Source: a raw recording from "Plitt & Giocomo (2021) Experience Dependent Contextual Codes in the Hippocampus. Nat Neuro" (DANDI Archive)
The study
Head-fixed mice ran virtual-reality tracks whose appearance could be blended between two extremes (morph 0 and 1) while hippocampal CA1 was imaged. The authors ask how prior experience shapes the way CA1 represents position and context.

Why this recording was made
It is one of many sessions, not chosen for its content. Male mouse R2 (CaMKII-cre) is a 'rare morph' animal, trained largely on the extremes. Excitatory neurons in the pyramidal layer express GCaMP6f, brighter as calcium rises with firing. Two-photon imaging; left: fluorescence; right: same field, rise above each pixel's clip median divided by local noise (bright spots are active cells, fine speckle is noise). 0-44.95 s, 140 frames, about 0.32 s apart, each averaging 5 raw frames, then smoothed over neighbouring frames, so brief events are blurred. Frames rigidly aligned; pixels binned 2x2; scale not recorded. Laps: 117 (morph 1) to 1.0 s; 118 (0.5) 2.8-15.3 s; 119 (0.75) 26.2-39.3 s; 120 (0) from 40.9 s. Reward 32.8 s; licking 5.5-13.0, 29.1-37.3, 43.7-45.0 s. Running is slowest about 32-36 s.

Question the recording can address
Which cells become active, when and where in the field, and does this relate to laps, track position, running, licking or reward?

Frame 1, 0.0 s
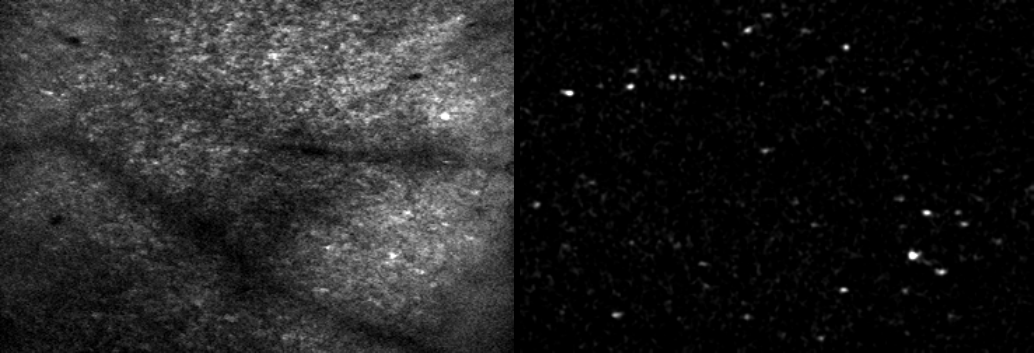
CA1 pyramidal neurons, packed as a sheet of small cell bodies, are being viewed through overlying tissue; the branching dark bands are probably shadows of blood vessels. GCaMP6f reports the calcium that enters when these excitatory cells fire, and its fluorescence outlasts the spikes by hundreds of milliseconds, so each bright cell reflects recent firing. In CA1 generally, a pyramidal cell is silent over most of an environment and fires in one or a few place fields, while local inhibition keeps the active set small. Changing the context can shift those fields or silence them, which is called remapping. Blending two familiar tracks tests whether the population follows the visual mixture or falls into a learned map.

Now the mouse is finishing lap 117, in the morph 1 context, without licking. Activity is sparse: roughly a dozen scattered cells stand clearly above their own medians, with several of the strongest in the well-labelled patch below the vessel shadow. Neighbours stay quiet, as expected if firing is selected cell by cell. One very bright cell above that shadow shows no matching rise, so its brightness is baseline, perhaps high expression. These active cells may have late-track fields, but only their return at later lap ends would support that.

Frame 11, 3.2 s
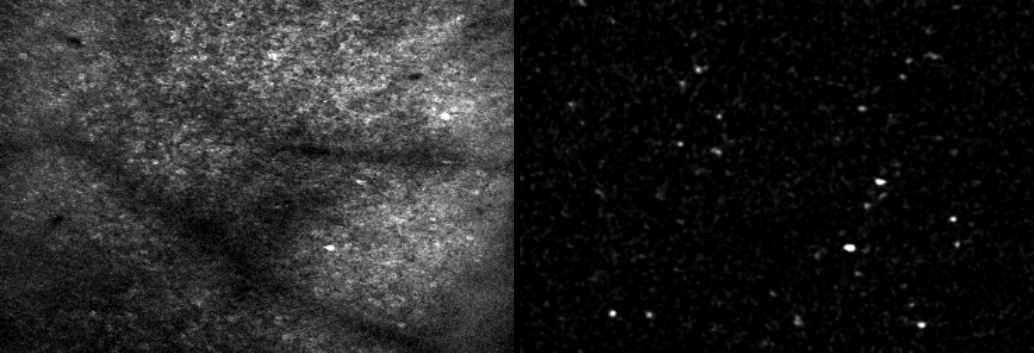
CA1 switches from its end-of-lap ensemble to an almost quiet state between laps, and then recruits a different set of cells as lap 118 (morph 0.5) begins. Up to 1.0 s the late-lap group is itself turning over: several cells in the patch below the vessel shadow fade while a few above it rise. By 1.6 s nearly all are back to baseline, about as fast as GCaMP6f decays once firing stops. The likely cause is loss of the track's visual cues, which help drive place-field firing.

The gap is not silent, although the mouse keeps running fast. A dim-region cell that was only weakly active at the lap's end fires strongly from 1.9 s, and from 2.3 s a patch cell with a weaker spot beside it joins, both before the new lap. By 3.2 s the patch cell is quiet and the dim-region cell is weaker, while new cells light up, including two strong ones at the patch's left and upper edges. These may have start-of-track fields, but one lap cannot separate position from the morph 0.5 context.

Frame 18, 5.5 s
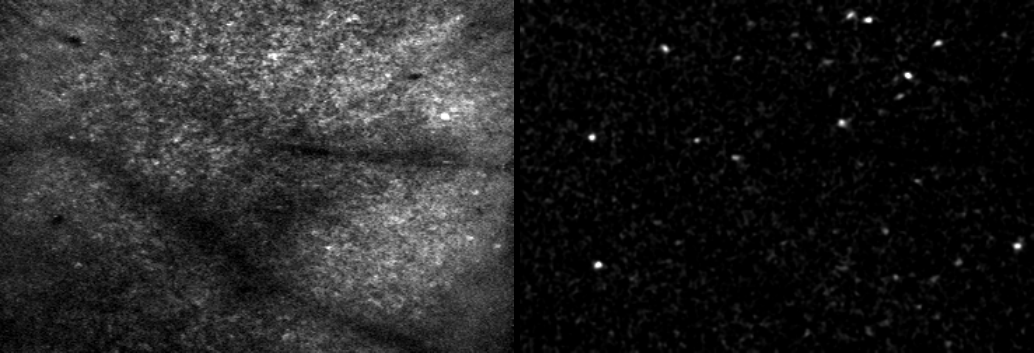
CA1 passes activity from one small group of pyramidal cells to the next as lap 118 proceeds, as expected if the mouse is running through successive place fields. The two strong cells at the patch's left and upper edges hold until 3.6 s, then fall sharply by 3.9 s and are near baseline by 4.5 s. A cell low in the patch outlasts them, fading only from 4.5 s. Meanwhile other cells, many of them above the vessel shadow, take over: one at upper left peaks near 4.5 s, while another at upper right rises by 4.9 s and stays bright.

By 5.5 s almost none of the starting set remains, and fresh cells light up at the top, far left, patch's right edge and dim region. In CA1 generally, neighbouring cells need not have neighbouring fields, so this scatter is unsurprising. Licking begins only at 5.5 s, so it cannot easily explain the earlier handovers; elapsed time or the morph 0.5 cues still could.

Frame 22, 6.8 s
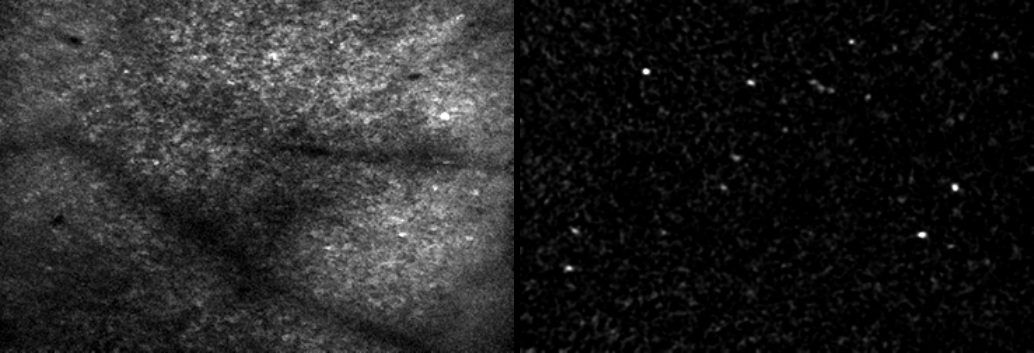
CA1 keeps handing activity along during lap 118, replacing nearly the whole ensemble in 1.3 s while the active set stays small. The cells that were bright at the top and upper right fade first, mostly by 6.1 s. The cell at the patch's right edge and one in the left dim region hold until 6.1 s, then drop by 6.5 s.

Their successors overlap with them: a cell above the vessel shadow on the right is strong at 6.1-6.5 s and already dim at 6.8 s, while two cells inside the patch rise by 6.5 s and stay bright. In the dim region a close neighbour peaks as the earlier cell fades, probably by chance given the scatter elsewhere.

Licking spans this whole interval, so licking as a constant state cannot select these successive cells. Changing position probably does, although elapsed time remains possible. Each bright period also includes GCaMP6f decay and smoothing, so the underlying firing was probably briefer.

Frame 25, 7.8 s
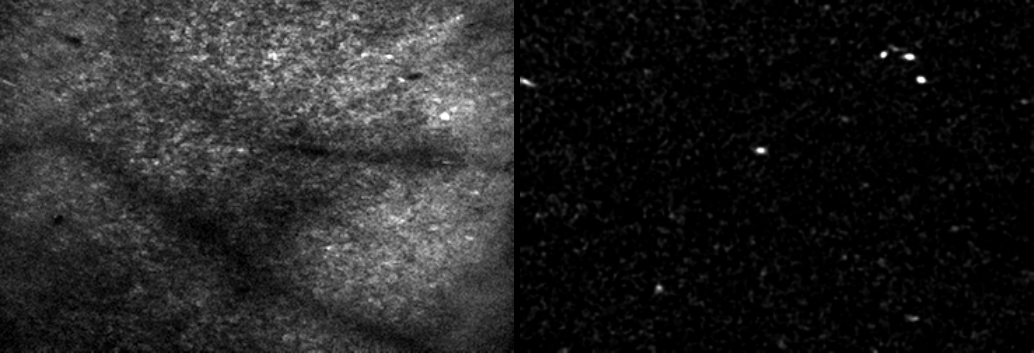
CA1 completes another handover on lap 118, and this one is abrupt: within about 0.6 s a new group of cells replaces almost all of the old one. The two patch cells noted at 6.8 s are already fading at 7.1 s and near baseline by 7.4 s, so their activity was brief. The strong upper-left cell holds to 7.1 s before dropping.

Two close neighbours at upper right are faint at 7.1 s and strong by 7.4 s, together with a cell just above the vessel shadow. A third upper-right cell follows at 7.8 s. An elongated signal at the far left edge rises with them and could be an obliquely cut process rather than a soma.

These cells probably have overlapping fields. Their grouping at upper right may be chance or locally shared input; one pass cannot tell. The patch, active moments ago, is now nearly silent. Licking continues throughout, so its mere presence still does not explain the switch.

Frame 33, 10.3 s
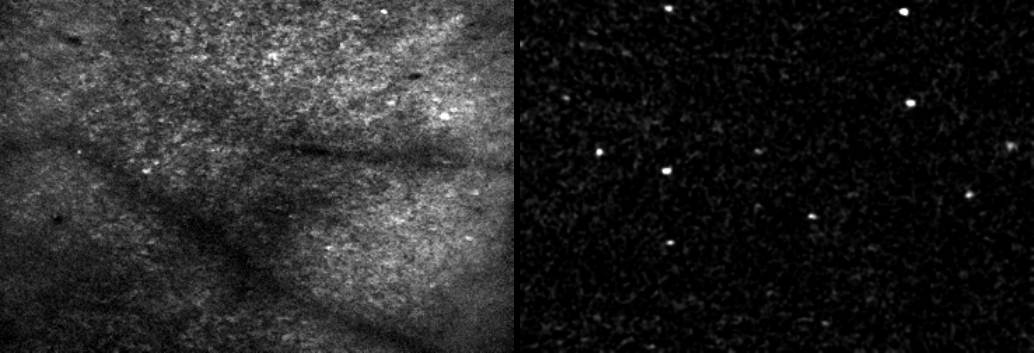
CA1 runs through two more handovers on lap 118: first to cells in the well-labelled patch, then to a set scattered across the whole field. As the upper-right group fades, two patch cells begin to rise at 8.1 s, and four are active by 8.7 s. Most have weakened by 9.1 s, and only one is still clear at 9.4 s. The cell just above the vessel shadow outlasts its original partners, dropping only at 9.1 s, so cells recruited together need not share the same field width.

The second set starts at 9.4 s. One right-hand cell holds to 10.3 s, while a neighbour nearer the shadow is already dim by 10.0 s. Cells at the top edge and on the left join by 10.0-10.3 s.

This wide scatter weakens the idea that shared local input grouped the earlier cells. Licking continues throughout and no reward is recorded on this lap, so reward delivery cannot drive these handovers; changing position remains the likelier cause.

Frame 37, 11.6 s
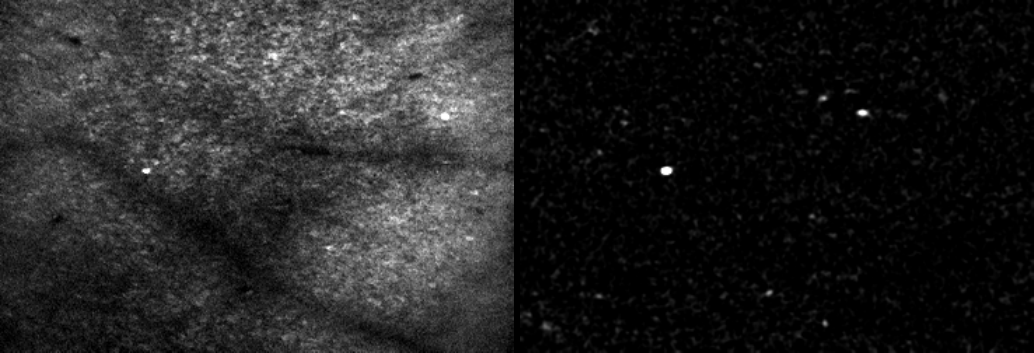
CA1 narrows from about ten active cells scattered across the field to two dominant ones, because most of the 10.3 s group stops firing and few cells replace it. The right-hand cell weakens sharply by 10.7 s, the one at the upper-right edge by 11.0 s, and the left and right-side stragglers fade by 11.3-11.6 s. An upper-left cell appears only briefly, at 10.7-11.0 s.

One survivor, beside the oblique vessel shadow, strengthens after 10.3 s and stays strong. GCaMP6f decay alone would make it dim, so it is probably still firing. The other, above the right-hand shadow, emerges at 10.7 s and is strong by 11.0 s. Its short tail, clearest until 11.3 s, may be a proximal dendrite sharing the calcium rise.

The mouse has slowed to about 10 cm/s here, its slowest on this lap, and is near 350-360 cm. Few new fields can then be entered, and a cell can fire for seconds inside a field of ordinary width; slowness could also lower firing overall. Licking continues while the active set shrinks, so licking alone does not set its size.

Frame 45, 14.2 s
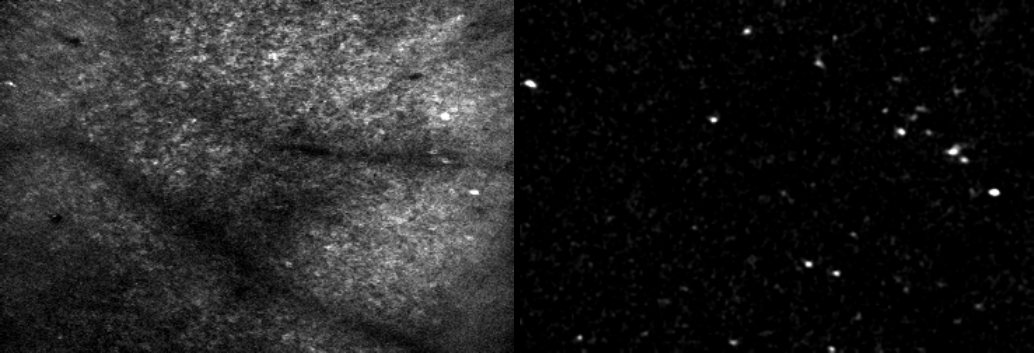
CA1 ends its two-cell phase and recruits a larger, scattered ensemble as lap 118 nears its end. The two dominant cells stay strong to 12.6 s, fade together by 12.9 s and are near baseline by 13.3 s. Over two seconds of sustained signal fits continued firing, and because the mouse was slow it crossed only about 30 cm in that time, so unusually broad fields need not be assumed.

The handover is staggered. A cell to the right of the one above the shadow appears at 12.6 s, peaks at 12.9 s and is already waning at 13.3 s, when a cell between the vessel shadows and others at the top join briefly. By 13.9 s a right-edge cell and one at the far left are strong, and by 14.2 s a close pair by the right-hand shadow and two cells in the lower patch have joined.

Licking stops at 13.0 s, but the first successor was already active, so the stop did not start the turnover. It could still contribute to the later expansion, as could position or the return to faster running. These cells are candidates for late-track fields, to be tested on lap 119.

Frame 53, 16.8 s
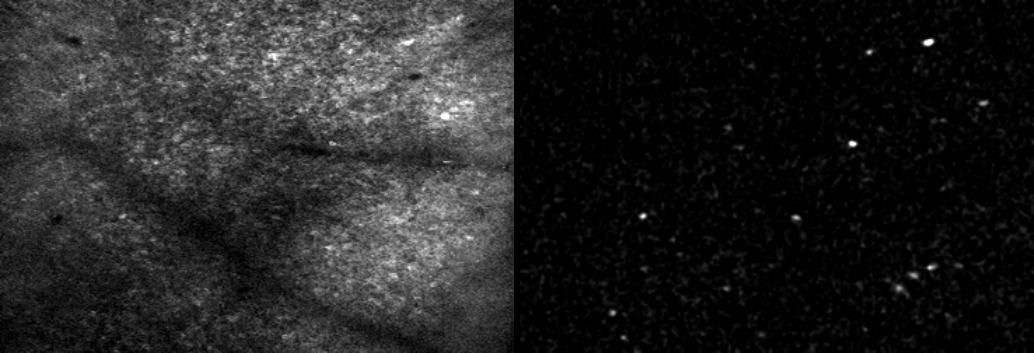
CA1 finishes lap 118 with one last handover that brings back cells from the end of lap 117, falls nearly quiet as the track ends, then recruits a small new set between laps. Most of the 14.2 s group persists to 14.6 s, but nearly all are gone by 15.2 s. Among the brief set above the shadows that fires from 14.2 s to about 15.5 s are three cells that fired in the last second of lap 117, in broadly the same order. They are good candidates for end-of-track fields shared by morphs 1 and 0.5.

The other lap-117 cells, including its strong patch cells, do not return. Partial remapping between the two morphs could explain this, although cells also skip laps.

The collapse again fits loss of visual cues, but it does not last. A cell just above the right-hand shadow emerges at 15.8 s and strengthens to 16.8 s, as does one in the left dim region; by 16.5 s others fire at upper right and weakly in the lower patch. The mouse is running but has no track and is not licking, so track position cannot explain this firing; self-motion, elapsed time or internally generated activity might.

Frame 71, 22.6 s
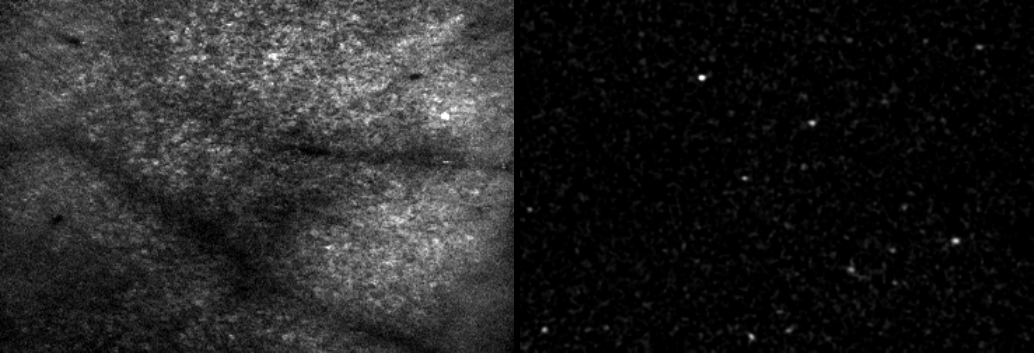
CA1 keeps a small, changing ensemble active well into the long gap between laps, so pyramidal firing here does not require track position. At 16.8-17.5 s the dim-region cell that fired strongly after lap 117 returns weakly, again one to two seconds after a track ended, which hints at a code for time or distance since that point. A different dim-region cell is strong from 17.5 s through 19.7 s before almost vanishing by 20.7 s. A patch right-edge cell appears weakly at 18.8 s, is strong by 19.7 s and persists to 22.6 s. Partners change faster: one upper-right cell is brilliant at 19.7 s and weak a second later, when about ten cells, mostly above the shadows, are active; few remain at 21.7 s, and an upper-left cell is new at 22.6 s.

The mouse runs at 40-60 cm/s throughout, and signals lasting two to three seconds outlast GCaMP6f decay, so this probably reflects continued firing during running rather than replay bursts of the kind seen at rest. In rats running in place, hippocampal cells fire at set times or distances into the run (PMC10712950). Loss of track cues may explain the initial collapse, but it does not keep CA1 silent.

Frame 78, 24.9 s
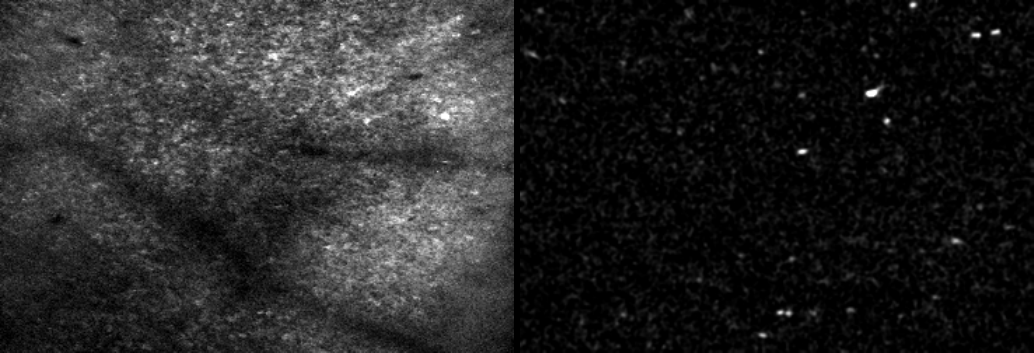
CA1 lets its gap ensemble nearly die out, then recruits a new group almost together, still without a track. The upper-left cell stays strong to 23.6 s and is faint by 24.3 s, as a cell above the vessel shadows brightens only briefly at 23.0 s. At that low point, a cell toward the bottom of the left dim region becomes the clearest one active; it holds to 24.3 s and then fades. The patch's right-edge cell weakens but lingers.

From 24.3 to 24.6 s at least five cells toward the upper right rise sharply. One dims by 24.9 s; the same cell already fired at about 20-20.7 s, so a cell can fire twice in one gap. Its neighbour stays strong with a short extension, perhaps a proximal dendrite, and another cell beside the shadow joins last.

The near-common onset could reflect a synchronous population burst or closely spaced steps of a sequence; smoothing hides the difference. It precedes lap 119 by over a second and occurs without licking, so neither lap start nor licking can trigger it. The mouse is running fast, which makes a rest-type replay burst less likely.

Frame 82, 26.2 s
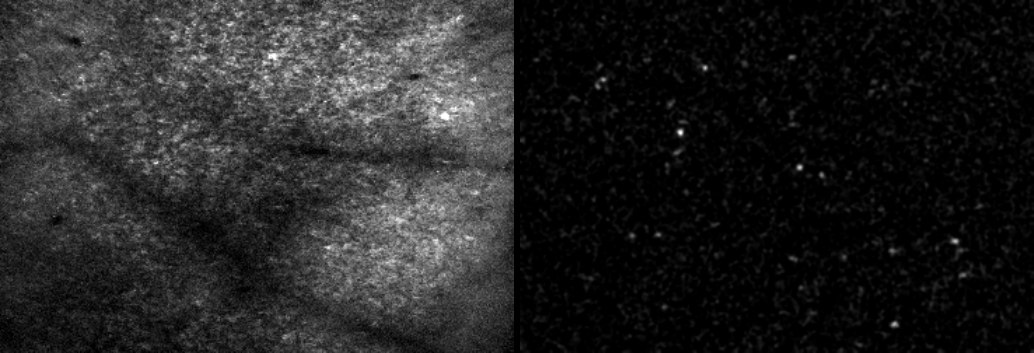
CA1 makes one more handover before the track returns, then starts lap 119 with only a weak, sparse ensemble. The upper-right group shuts down in steps: its top-edge pair is weak by 25.2 s, with one member lingering faintly, the cell with the extension is weak by 25.5 s, and the late-joining cell by the shadow is faint by 25.9 s. These staggered declines favour a rapid sequence over one synchronous burst, although different peak calcium loads could also spread them out.

Successors appear by 25.2 s, some toward the upper left and others low in the patch. An upper-left cell is strongest at 25.5-25.9 s and then weakens, while the lower-patch cells mostly fade. Meanwhile the patch's right-edge cell stays active, so it tracks neither handover; perhaps it is tied to the gap itself.

At lap onset, 26.2 s, a cell just below the right-hand shadow becomes clear, having been barely visible at 25.9 s. Smoothing makes it impossible to say whether track cues triggered it.

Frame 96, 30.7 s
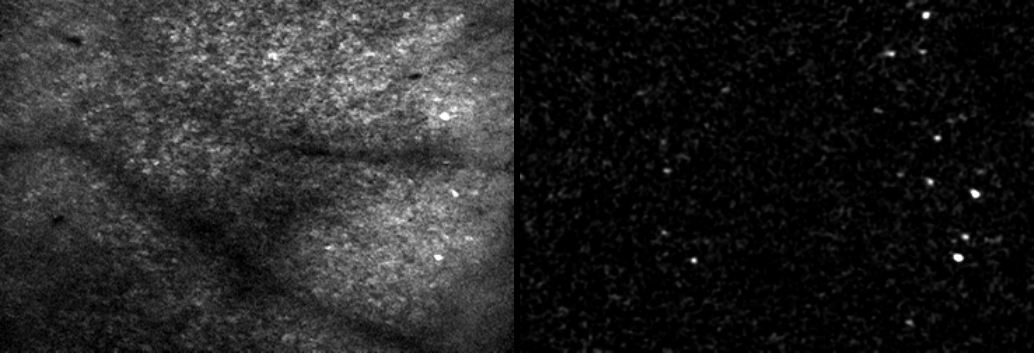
CA1 moves from its weak start into a full sequence of small ensembles on lap 119 (morph 0.75), and a few cells now repeat from lap 118, as expected of place cells. The cell below the right-hand shadow that appeared at lap onset is already gone by 26.8 s, when a patch cell, seen before at the end of lap 117, and a far right-edge cell are strong. By 27.8 s both have given way to an upper cell and a pair farther right. The right side is nearly silent at 28.5 s, while two cells above the shadow are strong.

An upper-left cell fires near 28.1 s, at about 130 cm; on lap 118 it fired at about 90 cm, in both cases before licking. A cell above the right-hand shadow fires at 29.1-29.8 s near 210 cm, against 190 cm before, although licking began close to it on both laps. Lap 118's opening pair is not evident at 26.8 s, so most of the early map differs, perhaps because the morph changed.

Licking starts at 29.1 s, after most of these handovers. By 30.7 s two right-hand patch cells, faint at 30.1 s, are very bright; reward is still two seconds away, so position or anticipation may drive them, but not its delivery.

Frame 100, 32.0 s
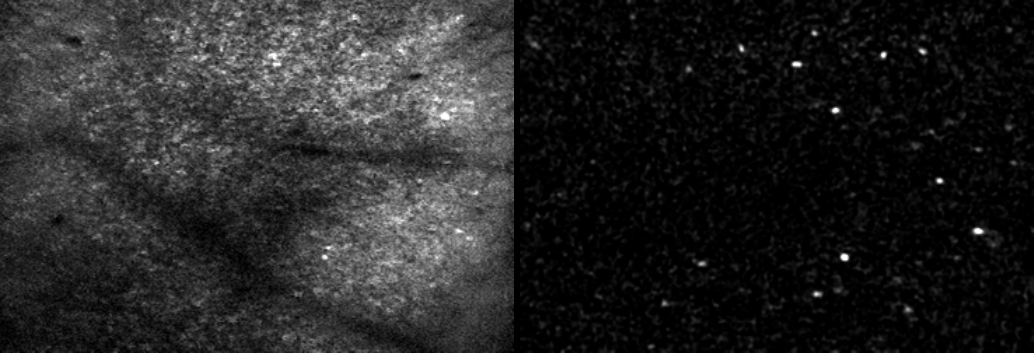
CA1 replaces its ensemble again on lap 119, in overlapping steps, before any reward arrives, and one step repeats a cell from lap 118 at almost the same place. The two bright right-hand patch cells hold to 31.0 s, dim by 31.4 s and are nearly gone by 31.7 s. A cell near the right-hand shadow stays strong to 31.4 s, then drops within one frame interval. An upper-right pair bridges the change, strong at 31.4-31.7 s and weaker by 32.0 s. One of this pair fired on lap 118 too: its peaks fall at about 298 cm then and 296 cm now, about five and a half seconds into each lap. That is what a place field would give, though elapsed time matches as well.

Successors begin with a low patch cell at 31.4 s. A right-edge cell, with a faint extension that may be a dendrite, and a cell toward the patch's left side follow by 31.7 s. By 32.0 s several cells above the shadows and one below the right-hand shadow have joined.

The cell beside the oblique shadow that dominated lap 118 near 350-370 cm fires only modestly at 31.0 s, near 275 cm, so it does not repeat its place. The mouse licks throughout, so licking alone cannot choose these cells; anticipation of reward or slowing could contribute.

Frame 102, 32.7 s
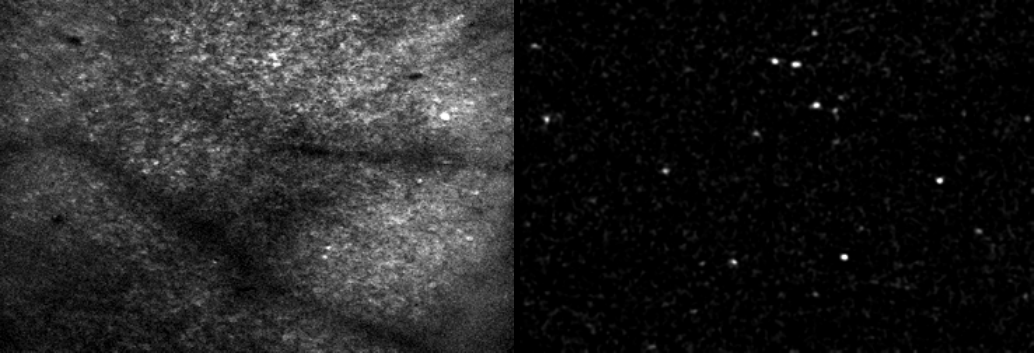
CA1 drops part of its pre-reward ensemble while keeping a stable core, just as running enters its slowest stretch. The pair toward the upper right and the low patch cell are nearly gone by 32.3 s, and the right-edge cell fades more gradually to 32.7 s. Three cells stay strong throughout: one above the shadows, one below the right-hand shadow and one toward the patch's left side. They are probably still firing, perhaps because the slowing mouse remains longer within their fields.

Replacement continues around them. Above the shadow, one cell rises by 32.3 s as its close neighbour declines, strongly by 32.7 s; another joins beside the persistent upper cell. Weaker signals also emerge at the far left, on the left and in the dim region.

The persistent trio was already active at 32.0 s, so reward delivery at 32.8 s did not start it; position, slowing or anticipation remain possible. The newest signals at 32.7 s are less certain, because smoothing could mix in activity from around delivery.

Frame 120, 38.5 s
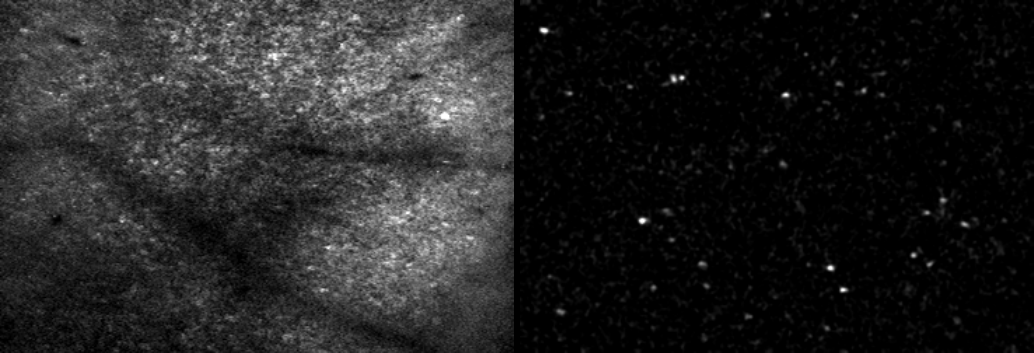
CA1 falls almost completely silent after reward, then rebuilds an ensemble that brings back cells from the end of lap 117. By 33.6 s the persistent trio has gone and a new set is active, mostly above the right-hand shadow. Reward could have contributed to this set, but slowing remains possible.

From 34.6 to 35.9 s essentially no cell stands out, although the tissue stays sharp and in view. The mouse is nearly still at about 325 cm and keeps licking, so neither occupying that place nor licking sustains detectable firing. Stillness and reward consumption, states in which ripples occur (PMC5263253), are likelier reasons, and ripple bursts could be too brief for this smoothed signal. Stillness alone need not silence CA1: in other head-fixed mice place cells kept coding location during immobility (PMC13400744).

Recovery starts before licking stops at 37.3 s. A cell by the oblique shadow is strong by 36.5 s, with two weaker partners, and fades by 37.5 s. By 38.5 s, near 400 cm, at least ten cells are active, and six of those firing since 37.8 s also fired late on lap 117. One of two cells low in the patch is among them; the other is new. Their return supports late-track fields shared by morphs 1 and 0.75.

